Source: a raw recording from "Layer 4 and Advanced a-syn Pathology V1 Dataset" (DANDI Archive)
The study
Alpha-synuclein preformed fibrils, which seed Lewy-like aggregates, were injected into mouse primary visual cortex (V1). Neuronal calcium was then imaged in vivo in layer 4 (Scnn1a-Cre:GCaMP8s mice, 3-6 months after injection) and at advanced pathology (Thy1-jRGECO1a mice, 11-13 months).

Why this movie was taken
It is one of many runs, visual or spontaneous, collected to follow V1 activity. It shows live Scnn1a-Cre:GCaMP8s mouse 1158 at 3 months; fibril or control injection is not stated. The run is labelled DG, read as drifting gratings; stimulus times are not stored. Two-photon GCaMP8s, mainly in layer 4 excitatory neurons, brightens when they fire and does not label aggregates. Left: fluorescence, fixed contrast. Right: same field, dF/F above each pixel's 30th percentile in this clip, 0% (black) to +76% (white); decreases are not shown, fine speckle is noise and embossed edges are tissue motion. The clip is 59.6 s from within a longer run (raw frames 354-953 of 1500, 10 Hz), 4 raw frames averaged, 0.4 s per movie frame, so fast events are blurred. Frames were rigidly aligned and smoothed; bleaching was not corrected. Depth and scale are not recorded; the picture may be rotated or mirrored. The clip was not chosen for its content and may be uneventful.

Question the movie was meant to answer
Which cells, if any, change in calcium signal during the run, when, and are any changes shared across the field?

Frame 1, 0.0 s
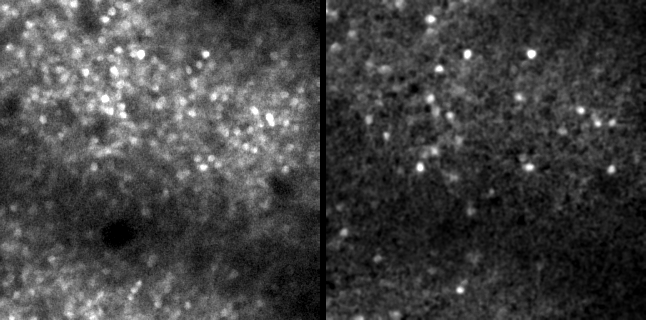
Layer 4 excitatory neurons of V1 receive visual input from the thalamus and pass it on to other cortical layers, and here they report their own firing. Spikes open voltage-gated calcium channels, calcium binds GCaMP8s, and the soma brightens, then fades as calcium is pumped out. The labelled somata pack into a broad band with a second patch beyond a dim, cell-poor zone. The round dark area in that zone is probably a blood vessel, and its shadow or uneven expression could explain the dimness. Baseline brightness mixes expression with activity, so dF/F is the better guide to firing.

At the start, the population is sparsely active. Roughly twenty to thirty scattered cells stand above their own baselines, a few at or near the top of the scale, while most of their labelled neighbours, often just as bright at rest, stay quiet. Active cells are compact and intermixed with silent ones, as expected in mouse V1, where preferred orientations are largely intermixed with only weak clustering (PMC4974656). The neuropil is raised as well, by roughly 13 to 21% above its baseline across the regions of the field, so the active somata sit on a modest shared elevation.

The run tests whether gratings or internal state recruit particular cells or the whole field. A single frame cannot separate these, and with treatment unstated, nothing here can be attributed to alpha-synuclein.

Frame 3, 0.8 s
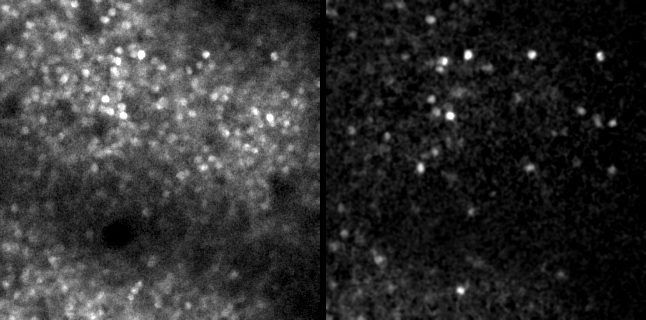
Layer 4 activity is changing hands: some neurons are recruited while others relax, and the surrounding neuropil quiets. A neuron at the sparsely labelled edge of the band goes from undetectable to near the top of the dF/F scale by 0.4 s and stays there, so it probably fired a burst. Another soma in the dense part of the band brightens stepwise, suggesting spikes accumulating calcium faster than it is cleared. Several cells active at the start dim progressively over 0.8 s, as expected when firing slows, calcium is extruded and GCaMP8s releases it. Two of the brightest cells persist, through continued firing or because their large signals are clipped by the scale.

The shared elevation between somata also falls, from about 20% to 3-6% in the band, but lingers at about 12% in the lower patch. Fading input to dendrites and axons could explain so uneven a fall better than a gain change could, although a small focus shift cannot be excluded. Somata rising against this decline argue for cell-specific recruitment; whether a grating changed is unknown.

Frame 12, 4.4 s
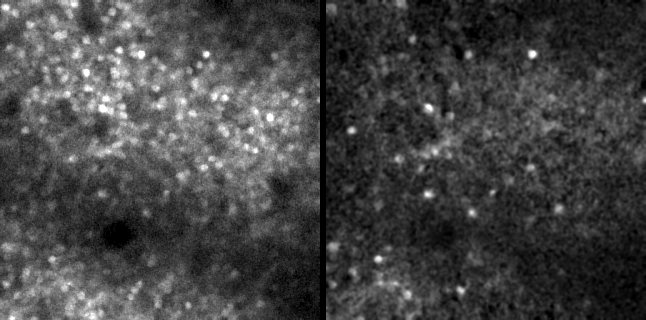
The active set of layer 4 neurons largely turns over, and the neuropil signal then rises with a new group. The neuron at the sparsely labelled edge fades after 1.6 s and sinks close to the haze by 4.4 s, a decline lasting seconds that fits calcium clearance after a burst, perhaps prolonged by trailing spikes. One neuron on the same side of the band stays bright, so it probably keeps firing. A lower-patch neuron and one at the band's left end light up by 1.6 s and persist, and two upper-band neurons brighten together near 3.2 s. By 4.4 s, further somata have lit up in the dense band, the cell-poor zone and the lower patch.

The diffuse signal vanishes at 2.4 s, then grows to 4.4 s, reaching about 20% in the right part of the band but 12% at its upper left, probably from shared activity in dendrites and axons. An oblique streak at the band's margin may be a process or a row of cells.

The dip near 2.4 s dims neuropil and persistently bright somata together, but resting somata keep their pattern and the tissue barely shifts, so motion or loss of focus explains little of it.

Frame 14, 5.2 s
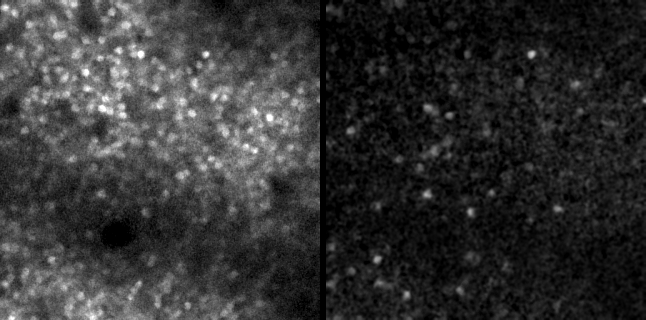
The shared elevation subsides and few layer 4 neurons join the active set, so this interval is mainly relaxation. The diffuse neuropil signal slips slightly by 4.8 s, then roughly halves across the band and lower patch by 5.2 s. Most active somata dim with it, including cells in the lower patch and the bright neuron in the dense band, consistent with calcium clearance after firing slows. The neuron at the upper margin dims only modestly, so it probably keeps firing, and several cells in the cell-poor zone also outlast the neuropil. One soma in the band brightens by 4.8 s and holds against the decline, which suggests cell-specific recruitment.

The drop probably reflects less shared synaptic and axonal activity: the tissue hardly moves over these frames and resting somata stay distinct, so motion and focus contribute little. The dark spots beside some bright somata are better read as quiet neighbours below their own baselines than as moving edges. The oblique streak fades in place into a thin line of small spots, which leaves both a process and a row of cells possible.

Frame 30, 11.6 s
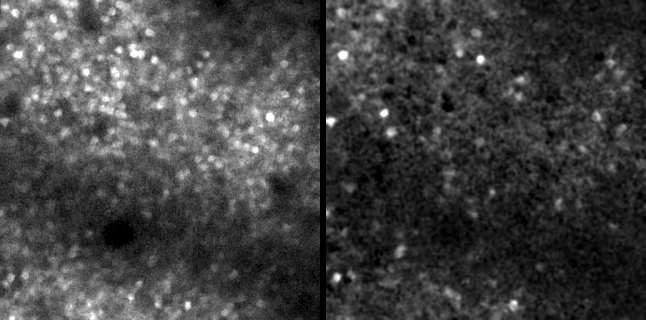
The layer 4 population falls nearly quiet, then recruits its largest active group so far. By 7.2 s most earlier responders have faded, including the neuron at the upper margin, which stays bright until 6.0 s and then drops within one 0.4 s step, ending a signal that lasted about 6 s. A lower-patch soma climbs from 6.4 s, reaches the top of the scale by 8.4 s and eases after 10.0 s, though it is still high at 11.6 s. Two neighbouring band neurons brighten by 8.4 s, dip by 9.6 s and climb again together, one to the top of the scale and the other to about 55%, which suggests partly shared drive. From 10.4 s neurons in the upper band, at its upper left, at the field's edge and in the lower patch join one after another, until about thirty stand clearly above the haze. A grating or an internal state change could drive this staggered recruitment.

Diffuse signal surges at 7.6-8.4 s, collapses at 9.6 s and returns, probably through neuropil activity, with some tissue motion around 9.2 s. The strongest new neurons persist through the dip, supporting real calcium elevation. One dark dense-band soma fails to rise with the haze, but its baseline is set by the whole clip, so lying slightly below it does not show inhibition.

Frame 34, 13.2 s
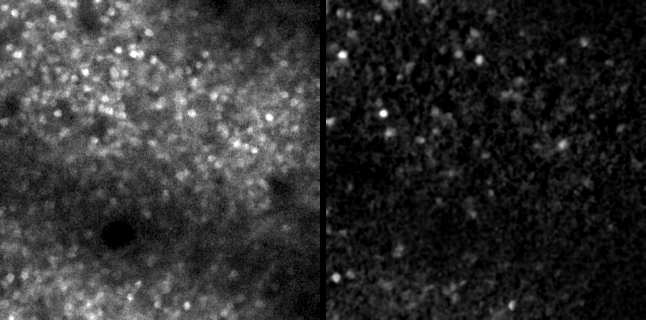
Layer 4 settles from its large active group toward sparser firing, with a few neurons staying active throughout. Diffuse signal persists through 12.8 s, then roughly halves across the band within one 0.4 s step. The soma that was climbing in the dense band holds near the top of the dF/F scale, as does a neuron at the band's upper left, so these cells probably keep firing. A third in the upper band stays strong to 12.8 s.

Other cells differ. The lower-patch neuron eases from about 60 to 43%, the paired band neuron fades after about 12.4 s and a cell at the field's edge declines stepwise, all fitting calcium clearance. Farther along the band, another soma strengthens from 12.4 to 13.2 s while its surroundings dim, pointing to cell-specific recruitment.

A small sideways shift explains the streaky texture at 12.8 s, but the tissue is still displaced at 13.2 s, so movement alone does not account for the fall; waning neuropil activity is more likely. The dark somata lose their contrast as the haze falls, which still gives no evidence of inhibition.

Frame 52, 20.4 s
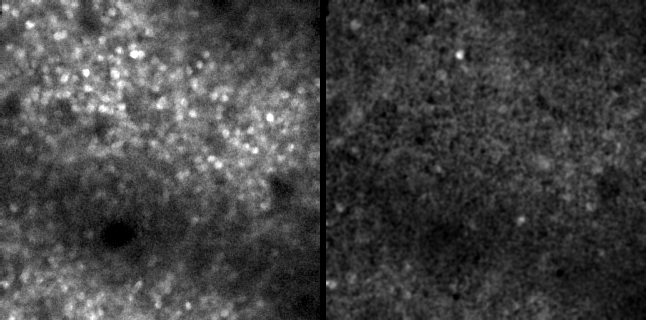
Layer 4 loses the group of neurons it was sustaining, recruits a second group briefly, and ends with a widespread elevation that few somata share. By 14.4 s the persistent neuron in the dense band has dimmed sharply, and it is gone by 15.6 s, consistent with firing slowing and calcium being cleared. Other band and lower-patch cells are active at 15.6 s. By 16.8 s the set has shifted again, including a close pair in the cell-poor zone. One neuron at the band's outer margin, bright at 16.8 s, fades through 19.2 s, while two dense-band neighbours become active together near 18.4 s, suggesting shared drive or coincidence.

Diffuse signal rises unevenly at 15.6 and 16.8 s, most toward the right of the field, and vanishes in one step after each. Neuropil activity could do this, since GCaMP8 sensors follow the rapid transients of axons and dendrites (PMC10060165). By 20.4 s diffuse signal covers almost the whole field, with one strongly active upper-band soma. Such elevations have now recurred about every 4 s, near 4, 8, 12, 16 and 20 s, a spacing that repeated gratings could set. The dips near 14.4 and 17.6 s dim somata and neuropil alike, so they do not establish network silence.

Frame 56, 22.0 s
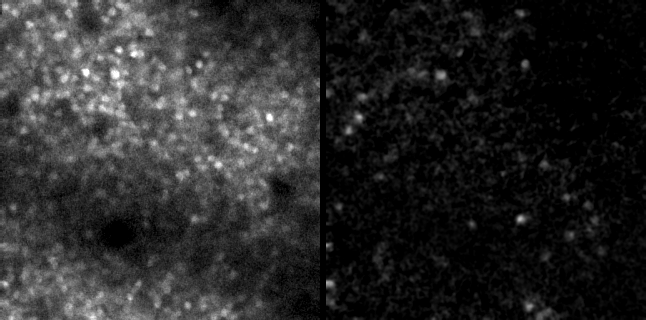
Layer 4 turns the shared elevation into a brief wave of selective firing, then loses most of the diffuse signal. By 20.8 s, within one 0.4 s step, neurons brighten at the upper and left edges of the field and at the band's lower margin, while the lone soma that was strong at 20.4 s fades. Near-synchronous onset in scattered cells fits a shared drive that only some neurons convert into spikes, though coincidence remains possible. A cell-poor-zone neuron, already rising at 20.4 s, climbs more gradually.

Their time courses then diverge. The edge and lower-margin cells mostly fade by 22.0 s, consistent with calcium clearance after short bursts, while the cell-poor-zone neuron builds to a peak near the top of the scale at 21.6 s and then drops to about 40%. A dense-band soma and a close pair at the band's left end stand out as their surroundings darken, so they probably keep firing.

The diffuse collapse at 22.0 s is deepest in the right of the band and toward the upper right, and follows displaced, dark-edged somata at 21.6 s. Resting somata also lose contrast at 21.6-22.4 s, so tissue movement probably exaggerates any drop in neuropil activity.

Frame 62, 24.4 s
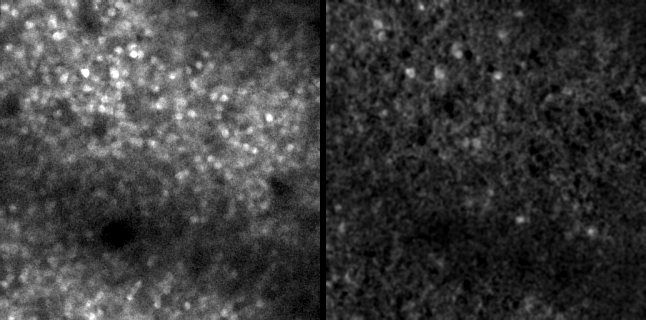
Layer 4 runs down its previous active set while two neurons cut by the field's edge near the lower patch take over, and a field-wide elevation then returns. The close pair at the band's left end fades from 22.0 s and is nearly gone by 23.2 s, and the dense-band soma beside it also weakens within one step, so their firing has probably slowed. One edge neuron, which had also brightened in the wave at 20.8 s, reaches the top of the scale at 22.8 s and both fade by 24.0 s. The upper dense-band neuron that was strong at 20.4 s re-emerges at 22.8 s and holds at a moderate level through 24.0 s, even through the field-wide dip at 23.6 s, which supports real, sustained firing. The cell-poor-zone neuron stays strong until 22.8 s, then declines gradually.

At 24.4 s diffuse signal jumps within 0.4 s, by 11 to 17% in every region, and a few somata stand out above it. It comes 4 s after the last such rise, which favours a paced neuropil input. A small sideways shift can account for the dark spots beside active cells, while resting somata keep their pattern, so a focus change is not required. The new bright somata still need confirmation.

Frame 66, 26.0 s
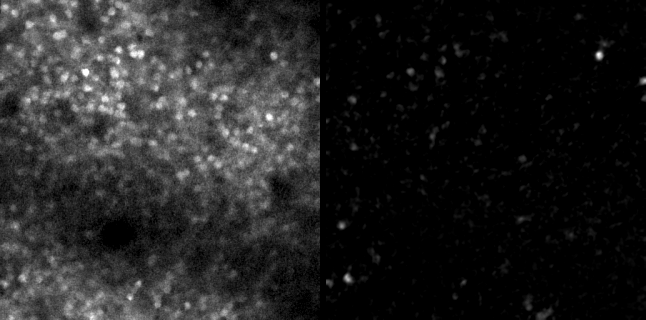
Layer 4 shifts its strongest firing from the dense band to scattered neurons near the field's margins, then loses the shared elevation. The neuron in the sparsely labelled region beyond the band, which burst at 0.4-1.6 s, fires again: it emerges at 24.8 s, nears the top of the dF/F scale by 25.2 s and stays high as the diffuse signal collapses at 26.0 s, so it probably fires a sustained burst. A neuron at the adjacent field edge strengthens with it. On the opposite side, a cell-poor-zone soma builds to 25.6 s and then eases, while a lower-patch neuron stands out only from 25.6 s. These staggered onsets favour separate spike trains over one synchronous event, though the first two may share drive.

Two cell-poor-zone neurons active at 24.4 s fade, consistent with calcium clearance. Several band somata remain weakly elevated at 26.0 s, so the 24.4 s rise included some real activity. The embossed texture at 25.6 s shows a small shift, but the tissue is displaced almost equally at 26.0 s and resting somata stay distinct, so the one-step collapse more likely reflects quieting neuropil than motion.

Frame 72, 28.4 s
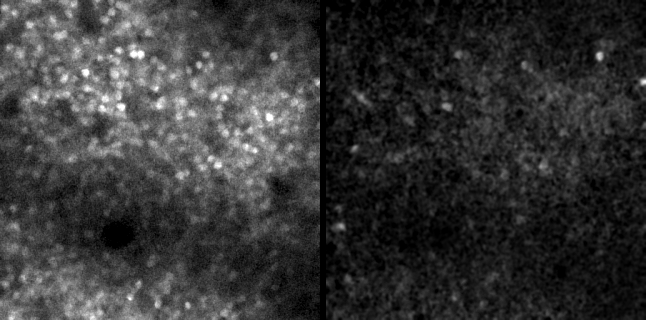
Layer 4 passes through a near-quiet spell of about a second and a half, then regains diffuse signal and a few active neurons. The neuron in the sparsely labelled region ends its burst: it dims stepwise from 26.4 to 27.6 s, as expected when calcium is cleared after firing slows, then brightens again by 28.4 s. That rebound exceeds the surrounding haze, so renewed spiking is likely. The neighbouring field-edge neuron remains elevated and strengthens with it, while the lower-patch cell fades to a trace by 26.8 s. A soma at the band's margin emerges weakly at 26.8 s and persists through the quiet frames, which favours modest cell-specific firing.

From 28.0 to 28.4 s the neuropil signal builds in two steps, reaching about 15% in the band on the side nearest the rebounding neuron but only 5% at the band's upper left, and two band somata brighten with it. Shared input to dendrites and axons could explain this uneven rise, which again follows the last by about 4 s; the tissue barely shifts, so motion explains little. One dark, soma-sized spot within the haze is again not evidence of inhibition.

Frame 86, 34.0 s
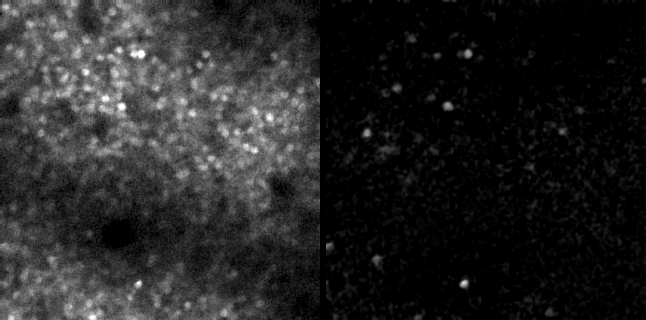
Layer 4 hands its strongest firing from the margin neurons to a few band neurons, whose activity swells over about three seconds and then relaxes. A dense-band soma, weak at 28.4 s, strengthens through 30.4 s as the diffuse signal collapses, so its rise is probably real spiking. A second soma nearer the band's upper margin emerges by 30.4 s, and both near the top of the dF/F scale by 32.0 s. They dim by 33.2 s but remain elevated at 34.0 s, fitting slower firing and incomplete calcium clearance. Overlapping activity with staggered onsets could reflect shared drive or coincidence. The rebounding neuron beyond the band and the field-edge neuron stay raised to 32.0 s, then fade away by 34.0 s.

The neuropil haze peaks at 31.6-32.0 s, turns patchy and is lost by 34.0 s. In the lower patch, one spot on a short beaded structure jumps from about 23 to 62% at 33.6 s and stays raised at 34.0 s, while the bead beside it, bright at the clip's start, does not. A calcium rise in one small cell or one part of a process could explain this, though somata lose some contrast from 32.4 s, so a slight focus shift may contribute.

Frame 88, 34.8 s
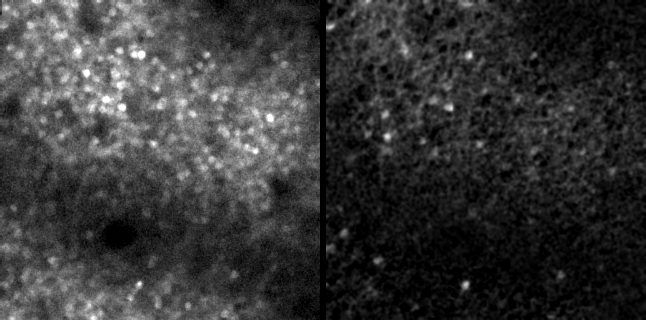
Layer 4 regains its shared elevation in two steps while one neuron at the band's left end takes over from its neighbour. That neuron emerges at 34.4 s, near a soma already active at 34.0 s, and climbs to about 55% by 34.8 s as the neighbour eases from 40 to 30% despite the growing haze. Opposite changes in nearby cells are hard to explain by a field-wide gain change and suggest separate spike trains, although displacement could alter their contrast. The two band neurons from the earlier swell remain elevated, probably through trailing spikes or slow calcium clearance. A few other somata in the band and at the upper field edge appear at 34.8 s and need confirmation.

The diffuse signal reaches about 15% in the band but only 3% in the lower patch, and so uneven a rise is consistent with shared input to dendrites and axons. Streaky texture and dark, soma-sized gaps at 34.8 s go with a small sideways shift, so motion contributes to the texture. The spot on the lower-patch structure persists through these changes, which modestly strengthens a calcium explanation without excluding a lasting focus shift.

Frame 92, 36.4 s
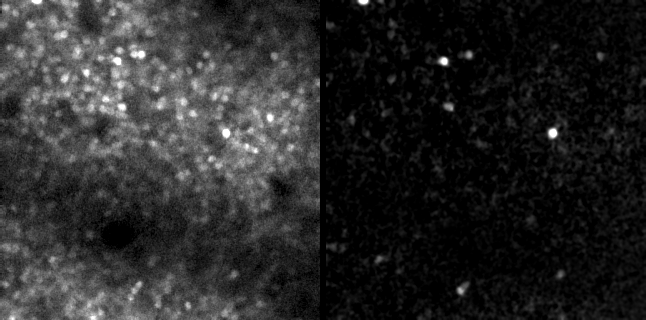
Layer 4 recruits three widely spaced neurons almost together, and they keep their high calcium signal as the rest of the population relaxes. By 35.2 s, one in the band's right part jumps from inconspicuous to the top of the dF/F scale and another at the upper field edge, just visible at 34.8 s, does the same, while a third in the upper dense band rises steeply and saturates by 35.6 s. Such steep onsets fit bursts of spikes. All three remain bright at 36.4 s, even as the diffuse signal collapses, so a gain change cannot explain them. A common drive reaching a few cells is possible, but one coincidence proves little.

The neuron at the band's left end fades stepwise and is nearly gone by 36.4 s, as expected from calcium clearance. The two neurons from the earlier swell stay moderately elevated.

On the lower-patch structure, the first spot fades to about 20% by 35.6 s and the bead beside it jumps to about 64% at 36.0 s. The beads keep their places, so sideways motion cannot produce the switch; alternating calcium in neighbouring cells or parts of one process is likelier, with a focus change less so.

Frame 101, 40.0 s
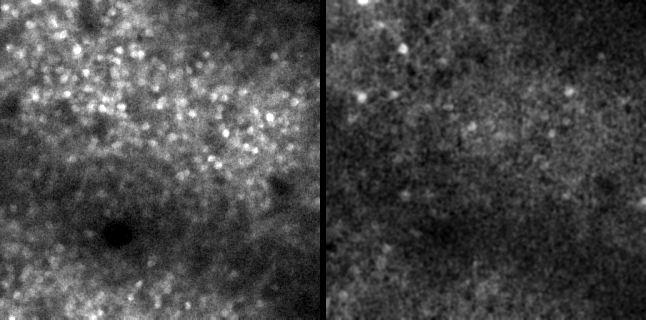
Layer 4 ends the burst carried by its three widely spaced neurons, and a different set replaces them. The right-band and upper-band neurons stay near the top of the dF/F scale through 37.6 s, then dim from 38.4 s as the whole field darkens. That dip alone could not show that firing slowed, but when the diffuse signal returns at 40.0 s the right-band neuron is barely above it and the upper-band neuron is only modestly raised, so calcium has probably been cleared. The upper-edge neuron instead rebrightens, through renewed spiking or because movement brings more of this cut-off cell into view.

The recurrently active neuron in the sparsely labelled region peaks again at 37.6 s, at about half of full scale or more, and fades. By 40.0 s two somata stand out at the band's left end, with weaker ones farther along; one of these was already faint at 39.2 s, before the haze returned, which favours real recruitment.

The lower-patch spots fade by 38.4 s and do not return with the haze, which favours calcium clearance. Embossed texture at 37.6 s shows slight motion, but resting somata keep their pattern through the dip at 38.0-39.2 s, so movement explains little of it.

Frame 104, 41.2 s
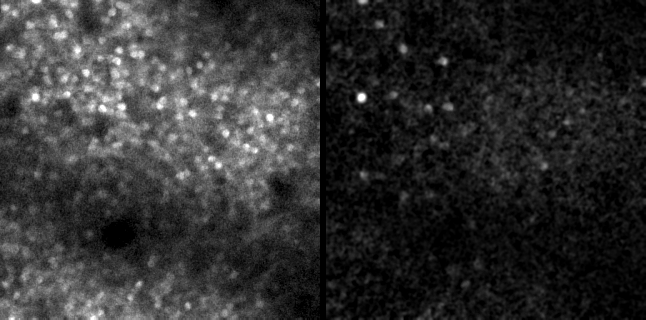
Layer 4 concentrates its activity in a small group of neurons at the band's left end while the shared elevation drains away. One of the two somata that stood out there at 40.0 s jumps to the top of the dF/F scale by 40.4 s and is still there at 41.2 s, as a sustained burst of spikes would produce. The other peaks at 40.4 s and then fades steadily, consistent with slowing spikes and calcium clearance.

Three more band neurons stand out by 40.8 s as the haze falls: one in the upper dense band and two close neighbours, all easing slightly by 41.2 s. Their persistence against a falling background favours cell-specific recruitment, perhaps by a partly shared input.

The diffuse signal falls over 1.2 s, lingering in the right part of the band. Active somata barely shift position and resting somata are, if anything, sharper than usual, so motion or loss of focus explains little of this; waning neuropil activity is the more plausible cause.

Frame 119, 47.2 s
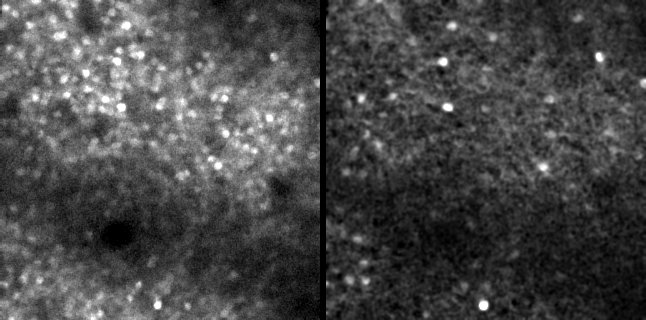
Layer 4 passes its firing from the band's left end to one neighbour, back again, then to the lower patch, and finally to widely scattered neurons. The left-end neuron dims by 42.4-42.8 s, as calcium clearance would produce, though the field-wide dip exaggerates it; it then regains the top of the scale by 44.0-44.8 s, fades by 46.8 s and is bright again at 47.2 s. One of the two close band neighbours climbs near the top of the dF/F scale through the first dip, fades by 45.2 s and returns by 46.8-47.2 s, suggesting two bursts. Its partner weakens instead, so a shared input to the pair looks less likely.

Upper-band neurons peak around 45.2 s. By 46.4 s two lower-patch neurons stand out; one then dims while the other holds, probably still firing.

At 47.2 s the neuron in the sparsely labelled region, its field-edge neighbour, the left-end neuron and several band somata are bright together, the most abrupt joint recruitment so far. Common drive is likely for some of them, but blurred, embossed texture at 46.4 s shows that motion may have hidden earlier onsets and inflated the shared rise.

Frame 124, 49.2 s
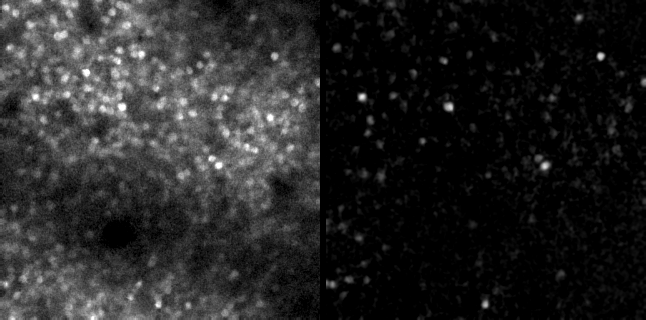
Layer 4's broadly active set unwinds neuron by neuron, before the shared elevation disappears. An upper-band neuron dims progressively from 47.6 s, and the lower-patch neuron and a dense-band soma follow from 48.4 s, as expected when each slows its firing and clears calcium on its own schedule. The neuron in the sparsely labelled region stays near the top of the dF/F scale through 48.8 s, so it probably keeps firing, while a second one nearby flares at 47.6 s and fades.

Recruitment continues against this trend. The left-end band neuron reaches its third peak around 48.4 s, about 4 s after its second, and the partner of an already active right-band soma becomes distinct by 48.8 s, favouring cell-specific spiking.

At 49.2 s the diffuse signal vanishes in one step and even the persistent somata dim. The cells hardly lose sharpness or shift sideways, so a focus change is unlikely; the loss fits a rapid fall of calcium in neuropil, which GCaMP8 sensors can follow (PMC10060165), although residual gain change cannot be excluded. It is not proof of network silence.

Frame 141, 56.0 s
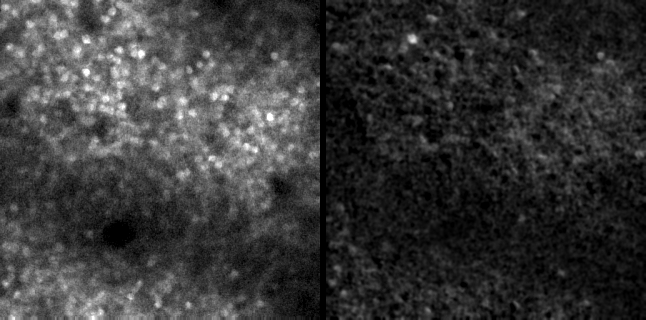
Layer 4 falls to its sparsest firing of the recent record, and single neurons then fire on their own. The neurons left from the earlier active set decay at different rates: the left-band soma is almost gone by 50.4 s and the right-band soma fades through 53.6 s. The dense-band soma dims to 51.2 s, brightens again to about 60% at 52.0-52.4 s and then declines to a trace by 54.8 s, so it probably fired again before its calcium was cleared.

The neuron in the sparsely labelled region has dimmed by 51.6 s, jumps to near the top of the dF/F scale at 52.4 s, then decays stepwise to 54.4 s. That rise far exceeds the accompanying haze, so another burst is likely; an upper-band neuron flares with it and fades within about a second.

At 56.0 s another upper-band soma, faintly active since 51.6 s, brightens sharply as diffuse signal spreads in one step, strongest in the right of the band, and few somata share it. The haze at 52.4 and 56.0 s keeps the roughly 4 s spacing of earlier rises. Embossed texture accompanies it, but the tissue hardly moves from 55.6 to 56.0 s, so motion explains little of the rise.

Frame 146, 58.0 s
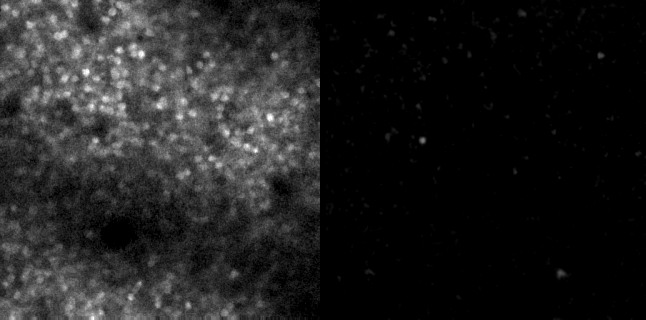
Layer 4 stays sparse as the shared elevation falls, returns and disappears again, with a few neurons firing on separate schedules. The upper-band soma that brightened at 56.0 s dims by 56.8 s, partly recovers at 57.2 s and is almost lost in the surrounding haze by 58.0 s, fitting short bursts followed by calcium clearance. A neuron at the field's edge flares at 56.4 s as the diffuse signal drops, then fades within about a second, so its brief response is probably real spiking.

Two neurons near the band's lower-left margin become distinct by 57.2 s; one then weakens while the other remains the clearest active soma at 58.0 s. A neuron on the sparsely labelled side and one in the lower patch also persist through the haze's swings, favouring continued low-rate firing or slow clearance over field-wide gain.

At 58.0 s, raw fluorescence also darkens across the field, right after embossed texture at 57.6 s. A small sideways shift goes with that texture, but resting somata keep their pattern, so quieting neuropil is a better explanation than lost focus; the near-empty dF/F field still does not prove network silence.

